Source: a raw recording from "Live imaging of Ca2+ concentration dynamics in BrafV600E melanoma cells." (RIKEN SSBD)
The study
The authors ask what triggers Ca2+ transients in mouse tumour cells, which they use as a proxy for prostaglandin E2 secretion. The archive holds intravital two-photon movies of tumours, wide-field movies of cultured cells given thromboxane receptor agonists, and whole-mouse bioluminescence movies.

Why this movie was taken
It is one of at least two recordings of parental (not knocked-out) BrafV600E melanoma at day 10 after implantation; other movies cover untreated, macrophage-depleted and Ptgs2-knockout tumours. The usual window is days 3-5, so this set presumably samples a later tumour age (inferred). A subcutaneous tumour is imaged at 930 nm through a skin flap in an anaesthetised mouse. No stimulus or drug is recorded. Green: GCaMP6s in the tumour cells, brighter when cytosolic Ca2+ rises; steady brightness may also reflect expression level or autofluorescence. Blue: second-harmonic signal, mainly collagen. Channel identities are inferred. Single optical plane, 0.552 µm per pixel (field about 283 µm wide), 101 frames, one every 6 s, 0 to 601 s. Lightly smoothed, fixed contrast, a final off-schedule frame removed. Tissue motion and focus drift are not corrected, so shifts, streaks or cells entering or leaving the plane can mimic signal changes.

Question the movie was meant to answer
Do tumour cells in a day-10 parental tumour show changes in Ca2+ without added stimulus, and if so, in which cells, how often and for how long?

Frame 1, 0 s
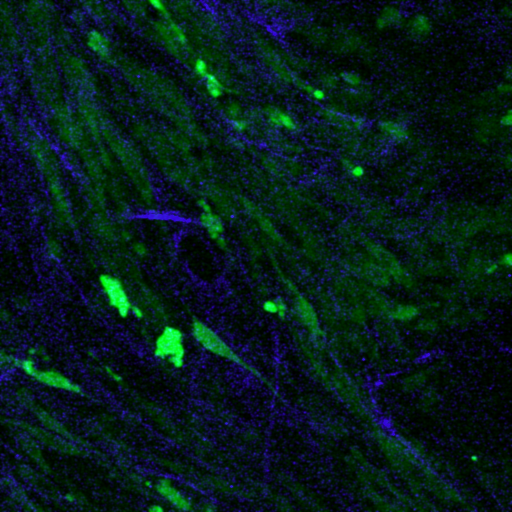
This is living melanoma in its stroma: BrafV600E tumour cells carry GCaMP6s, and collagen fibres, seen by second harmonic, run between them. In a resting cell, pumps hold cytosolic Ca2+ near 100 nM. Receptors coupled to Gq can release Ca2+ from the ER through IP3, and store-operated channels can then prolong the rise. Ca2+ also helps activate the phospholipase A2 that frees arachidonic acid for COX-2 (Ptgs2), which is why the authors read transients as a proxy for PGE2 secretion. The movie asks whether such transients arise without added stimulus at day 10.

Most tumour cells look quiet at the start: long, dim spindles lie in parallel bundles, roughly aligned with the collagen, and one well-resolved spindle with a tapering process has moderate, even GCaMP6s signal. Beside it, two compact, ragged-edged cells about 20-25 µm long are far brighter. They could be caught mid-transient, but a single frame cannot separate that from high expression, sustained Ca2+ overload in damaged cells, or autofluorescent macrophages loaded with debris. The bright beads of about 6 µm scattered among the cells are probably fragments or apoptotic bodies. A dark round space rimmed by faint collagen may be a vessel or adipocyte. Only rise and decay within a stationary cell will identify signalling.

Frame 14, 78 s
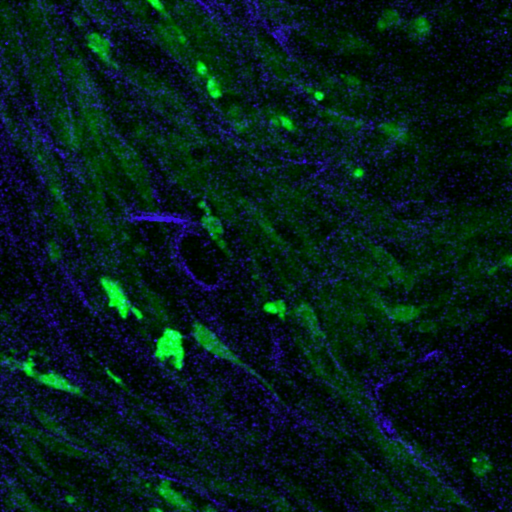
One cell has probably just raised its Ca2+. A rounded, patchy cell about 11 µm across brightens around the isolated small bead near the tumour's dark margin: it is barely above background through 54 s, faint at 66 s and about four times its 54 s level at 78 s. The bead neither moves nor changes brightness, so the cell did not crawl in sideways. IP3-driven release or Ca2+ entry could lift a dim GCaMP6s cell into view this fast. The plane is creeping slowly, since the collagen rim of the dark space sharpens while a nearby spindle loses its thin process. Other structures around this cell change far less than fourfold, however, so a Ca2+ rise is likelier than refocusing, and its decay will be the test.

The elongated cell near the ragged pair also brightens, by about 40% between 0 and 48 s while cells and collagen around it hold almost still, then eases back by 78 s. A small, slow Ca2+ rise is possible. The two ragged cells stay bright with unchanged outlines for 78 s, which argues against brief transients. Sustained Ca2+ overload, high expression or autofluorescence fit better, though clipped brightness could hide fluctuations. The well-resolved spindle and the parallel bundles show no clear transient, consistent with resting Ca2+.

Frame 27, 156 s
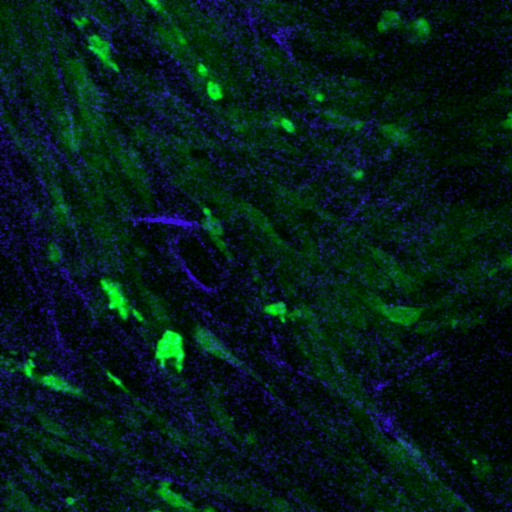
The rounded cell near the dark margin is completing what looks like a Ca2+ transient. Its body peaks at about 84 s, loses half of its rise by about 114 s and is below 40% of peak at 156 s, while its bead stays put. A width at half height near 40 s suits pumps clearing a brief release or entry; in an untreated tumour from the same study, clear flashes in stationary cells last about 30-70 s. Creep of the tissue in depth is the rival explanation: two isolated beads dim, the collagen rim of the dark space changes, and the well-resolved spindle pales and loses much of its process. Those changes run steadily in one direction, whereas this cell rises and falls, so signalling is favoured unless a thin cell simply crossed the section.

A plump cell among the dim bundles gains moderate GCaMP6s signal as its outline changes from oval to a sharp wedge, which suggests a new optical section more than a Ca2+ rise. The two ragged cells remain bright beyond 150 s, although the upper one begins to soften with the same creep; this further weakens a brief transient and favours sustained Ca2+ overload, high expression or autofluorescence. The dim bundles probably remain near resting Ca2+.

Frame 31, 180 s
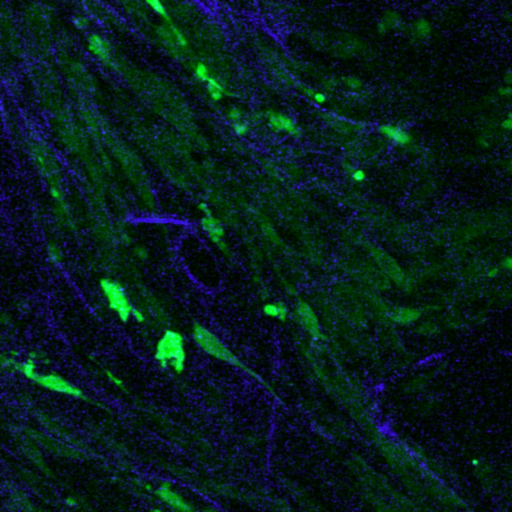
The tumour itself, rather than its Ca2+, has shifted: after creeping steadily, the tissue slips back close to the depth it held at the start, mostly in the single step between 174 and 180 s. Cells brighten and dim together with the matrix. The well-resolved spindle regains its signal and full tapering process, and the elongated cell near the ragged pair brightens as its thin tail sharpens. Meanwhile the paired rounded cells at the far margin fade and the wedge-shaped cell pales. Collagen, which cannot report Ca2+, changes in the same step, and strands seen at 0 s return between the cells and along the tumour edge. A twitch or release of tension could cause this; a Ca2+ wave would not move fibres in and out of view.

One spindle beside the central bright cluster begins to show at 174 s and is clear by 180 s; it was visible at 0 s, so it has been sectioned again. The spindle's recovery supports the earlier reading that its paling was due to depth. The two ragged cells stay bright through the shift, so sustained signal still fits them best. The patchy rounded cell is again little more than its bead, as it was before its rise, and no new transient appears.

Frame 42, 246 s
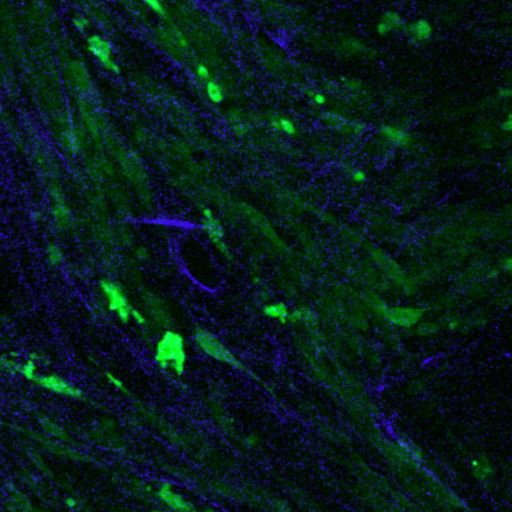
The tumour resumes its slow creep through depth after the abrupt shift, which gives the rounded cell a direct test. The section passes again, at about 192-210 s, through the depth where this cell had shone at 72-90 s. This time its body is less than half as bright, while the bead beside it matches its earlier brightness. Depth therefore cannot explain the first episode, and a Ca2+ transient, rising in about 20 s and lasting about 40 s at half height, is the better reading. The body then gains modestly to 246 s, reaching only what it showed at that depth late in its decay, so this second appearance is so far no more than resectioning.

Other cells follow the creep. The well-resolved spindle pales and loses the end of its process, the elongated cell by the ragged pair loses its tail, and the spindle beside the central cluster fades. Meanwhile the paired rounded cells at the far margin brighten and the wedge-shaped cell regains its sharp outline. Collagen changes too: strands at the tumour edge fade while the rim of the dark space thickens on one side. The ragged pair stays bright beyond four minutes, so sustained Ca2+ overload, high expression or autofluorescence remain likelier than a brief transient.

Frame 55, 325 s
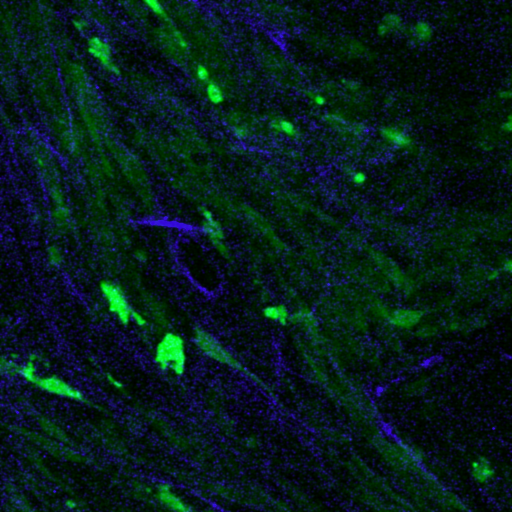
The patchy rounded cell raises its Ca2+ a second time, and now holds it. Its body roughly triples between 246 and 276 s, before any abrupt movement and while the section only creeps; at the same depths around 132-162 s it was less than a third as bright. Ca2+ entry through store-operated channels could sustain such a rise, though nothing here reports the source.

The tumour then jolts. At 282 s it jumps one frame further along its creep, so the paired rounded cells brighten and the elongated cell pales. At 288 s it snaps back toward the starting plane: the elongated cell brightens with its thin tail, the paired cells and wedge-shaped cell pale, the thin process beside the ragged pair shrinks, and collagen strands and the rim of the dark space change with them. The elongated cell holds its brightness to 325 s, at the level seen after the 180 s shift, so depth explains it. The rounded cell drops with the snap but stays about three times brighter than at this depth near 200 s, and remains bright to 325 s. Its elevation is therefore a lasting signal change.

The ragged pair remains bright beyond five minutes, still favouring sustained Ca2+ overload, high expression or autofluorescence, and the dim bundles show no clear transient.

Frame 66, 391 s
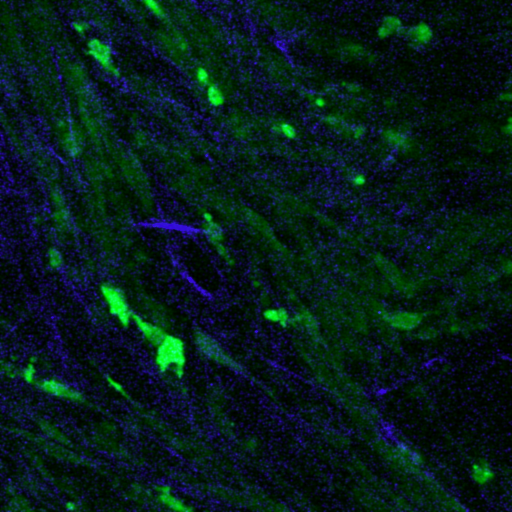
A signal is spreading through the gap between the two ragged cells. The gap beside the stub near the upper cell gains a dim glow by about 355-361 s and is clearly filled by 379 s. A bright wedge joins the pair at 391 s. The glow starts at the stub, and its leading edge moves toward the lower cell at roughly 0.3 µm/s while everything behind it brightens. Ca2+ rising and spreading in a process or dim third cell already there would look like this, as would cytoplasm flowing into a thickening protrusion; a process extending 14 µm this quickly would be fast. Resectioning does not explain it: the gap was empty at every depth sampled before, including the deeper plane at 282 s and the same depth near 160 and 270 s.

Other changes do follow the tumour's renewed creep in depth. The elongated cell fades gradually, the paired rounded cells at the far margin brighten, the well-resolved spindle pales and the collagen rim around the dark space changes. The elongated cell's fading repeats its behaviour after the 180 s shift. The patchy rounded cell stays bright, still well above its first-pass level at this depth, so its second Ca2+ rise has lasted about two minutes.

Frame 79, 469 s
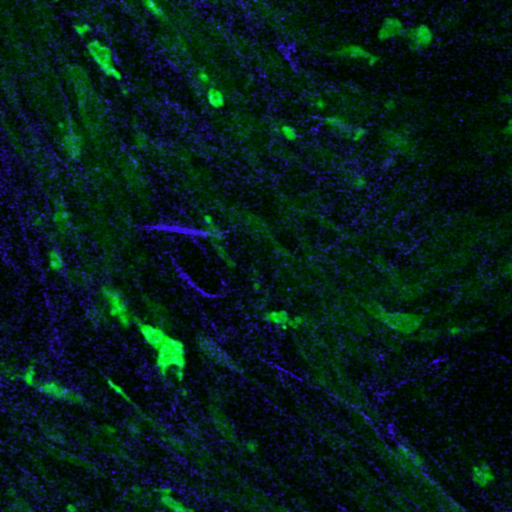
The structure joining the ragged pair fills and holds. It thickens from a thin wedge into a broad arm continuous with the lower cell, reaching about ten times the original signal of the gap by 433 s and then levelling off. It shows no decay, so it is either a lasting Ca2+ elevation in a process or neighbouring cell, or a process newly filled with indicator; it is not a brief transient. The upper ragged cell meanwhile fades and its edges soften. It had softened equally when the tissue jumped to this depth at 282 s, and collagen around the dark space changes too, so loss of focus explains it better than falling Ca2+.

A second cell now switches to a brighter state. A spindle about 22 µm long, beside the paired rounded cells, is a faint smear until about 445 s, then more than doubles by 463 s and holds at 469 s. The section was only creeping, and at the same depth at 282 s this cell was less than half as bright. A Ca2+ rise within about 20 s is therefore likely. The patchy rounded cell stays elevated, though dimmer than at this depth at 282 s, so its Ca2+ may be declining slowly.

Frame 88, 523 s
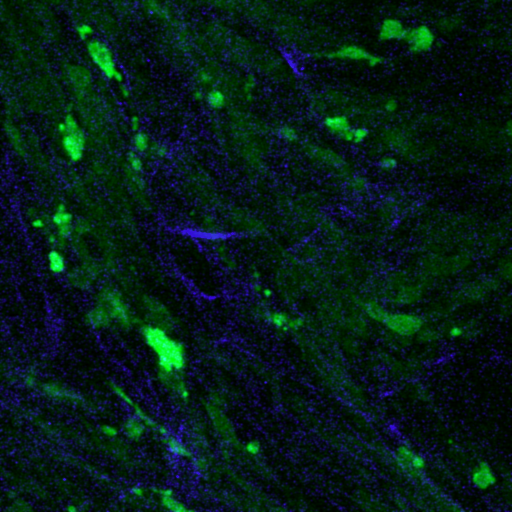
The tumour jumps in depth again, almost entirely between 517 and 523 s, and several cells brighten together without that being a Ca2+ response. A compact cell among the parallel bundles, the beaded group near it and a lobed cell beside the isolated beads go from dim to bright in one 6 s step. Gq-driven release or a spreading signal could be that fast, but other cells and beads dim in the same step, and collagen changes too: the fibre by the dark space alters in position and length.

The paired rounded cells stay bright, so the shift continues the slow creep, as the one-frame jump at 282 s did, and reaches the deepest plane so far. The upper ragged cell abruptly becomes a dim, broader shape, supporting loss of focus. Its partner loses the narrow tip of its arm but keeps the rest of the arm and a saturated core beyond 8.5 minutes, again unlike a brief transient. The spindle beside the paired cells has stayed bright for about a minute since its rise, as a sustained Ca2+ elevation would, and the patchy rounded cell also remains bright. Both gain a little more here as the section deepens, so only their persistence, not this last increment, bears on signalling.

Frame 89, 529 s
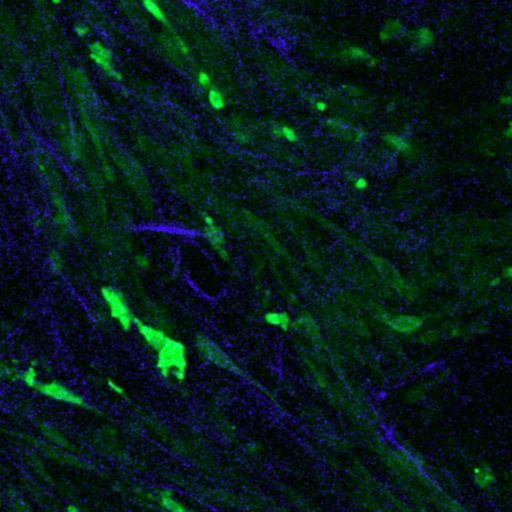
The tumour snaps back through depth in one 6 s step, undoing the 523 s jump and several minutes of creep as well, so this is recoil (perhaps a twitch or released tension) and not Ca2+ signalling. It returns the section to about the depth of 240 and 350 s, and so separates real changes from refocusing. The upper ragged cell regains its bright, sharp-edged body, confirming that its fading was loss of focus. The elongated cell brightens with its thin tail for a third time, the paired rounded cells pale and collagen shifts, all as depth predicts.

Three changes survive the return. The arm between the ragged cells is still there, about ten times brighter than the empty gap once seen at this depth. The spindle beside the paired cells dims from its 523 s level, yet is about twice as bright as at this depth before its rise. The patchy rounded cell drops to a moderate body around its bead, but remains clearly brighter than at this depth in the first four minutes. These cells have changed state: sustained Ca2+ elevation fits the spindle and rounded cell, while the arm could also be a filled or newly formed process. The ragged pair's persistence near nine minutes still favours sustained overload, high expression or autofluorescence.

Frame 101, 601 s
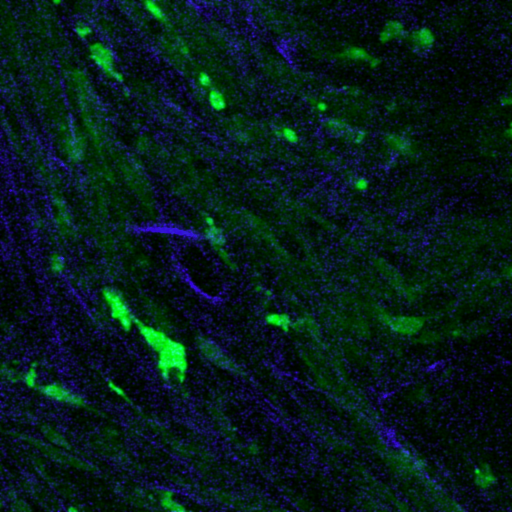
The recording ends with three lasting signal changes in place and no new transient. As the tissue creeps in depth again, the arm joining the ragged pair stays bright, four minutes after it first appeared. The spindle beside the paired rounded cells still has about twice the signal it had at these depths before its rise, now more than two minutes ago. The patchy rounded cell's body fills in modestly around its bead, still more than twice its first-pass level at the same depth but dimmer than around 370-390 s. Its second Ca2+ elevation therefore seems to be decaying slowly over minutes.

The elongated cell fades gradually and its tail weakens, the third such decline during creep, so depth explains it better than Ca2+ clearance. The wedge-shaped cell changes shape, the paired rounded cells brighten modestly and collagen around the dark space extends into a longer arc. The well-resolved spindle is now dimmer than at the same depth early in the recording, so a slow fall in its Ca2+ or indicator, or local displacement, is possible. The ragged pair remains bright at ten minutes, still consistent with sustained Ca2+ overload, high expression or autofluorescence. Most tumour cells in this plane probably stay near resting Ca2+, but small or sub-6 s rises, and fluctuations hidden by saturation or movement, cannot be excluded.

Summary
BrafV600E melanoma cells carry GCaMP6s, which brightens when Ca2+ leaves the ER through IP3 receptors or enters across the plasma membrane, and dims as pumps clear it. Most tumour cells here are dim spindles lying roughly along collagen, and they stay dim for ten minutes, probably near resting Ca2+. Many brightness changes follow tissue movement. The tumour creeps steadily through depth, snaps back at 174-180, 288 and 529 s, and makes one-frame jumps further along the creep at 282 and 523 s. Collagen, which cannot report Ca2+, changes with it. Because the same depths are revisited, real changes can be told apart. The elongated cell, paired rounded cells and upper ragged cell largely repeat their brightness at each depth. Three structures do not. The patchy rounded cell rises and falls between about 60 and 150 s, then rises again at 252-276 s and stays elevated. Signal spreads through the gap between the ragged cells from about 355 s, forming an arm by 433 s that remains at 601 s. A spindle beside the paired cells more than doubles at 445-463 s and stays brighter.

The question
Yes, probably, in a few cells. Without added stimulus, the rounded cell shows one brief Ca2+ transient (peak near 84 s, about 40 s at half height) and a second rise lasting over five minutes, with slow decline. The spindle shows one rise of about 20 s that had not decayed after two minutes. The arm may be a third sustained Ca2+ elevation, or a process filling with indicator. Matched depths support this: at the depth of 72-90 s the rounded cell was less than half as bright at 192-210 s, and at 529 s the arm and spindle persist at a depth where both had been dark or faint. Two or three active structures in one plane are too few for a rate. In an untreated tumour from the same study, most clear transients last 30-70 s; lasting rises dominate here. In another melanoma, spontaneous Ca2+ influxes lasted under 30 s, and influxes longer than that appeared in cells touched by killer T cells (PMC7681101), but no T cell is labelled here. Small, sub-6 s, saturated or out-of-plane changes could be missed, and one plane cannot represent day-10 tumours generally.

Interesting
First, the arm fills from the stub toward the lower cell at roughly 0.3 µm/s, joining two persistently bright, ragged cells. This could be spreading Ca2+ overload in a damaged cell, a process filling with cytoplasm, or movement of an autofluorescent, debris-filled macrophage. I am confident that it is a real change and not of its cause. A Ca2+-insensitive red reference, a macrophage marker and a dead-cell dye would separate these.

Second, the rounded cell and the spindle keep raised signal for minutes. Whether this drives PGE2 release is unknown; in epithelial cells only about a tenth of spontaneous Ca2+ transients triggered a detectable PGE2 response in neighbours (PMC10945702). My confidence in the signal change is moderate to high. A PKA reporter in neighbouring cells, with COX-2 inhibition and labelled T cells, would test its cause and effect.

Third, beads and beaded cells lie among the spindles, and many more appear in the plane sampled at 523 s. They may be apoptotic bodies, blebs or engulfed debris. My confidence is low to moderate, since no formation was seen. Annexin V or a caspase reporter in repeated z-stacks, with macrophages labelled, would test it.

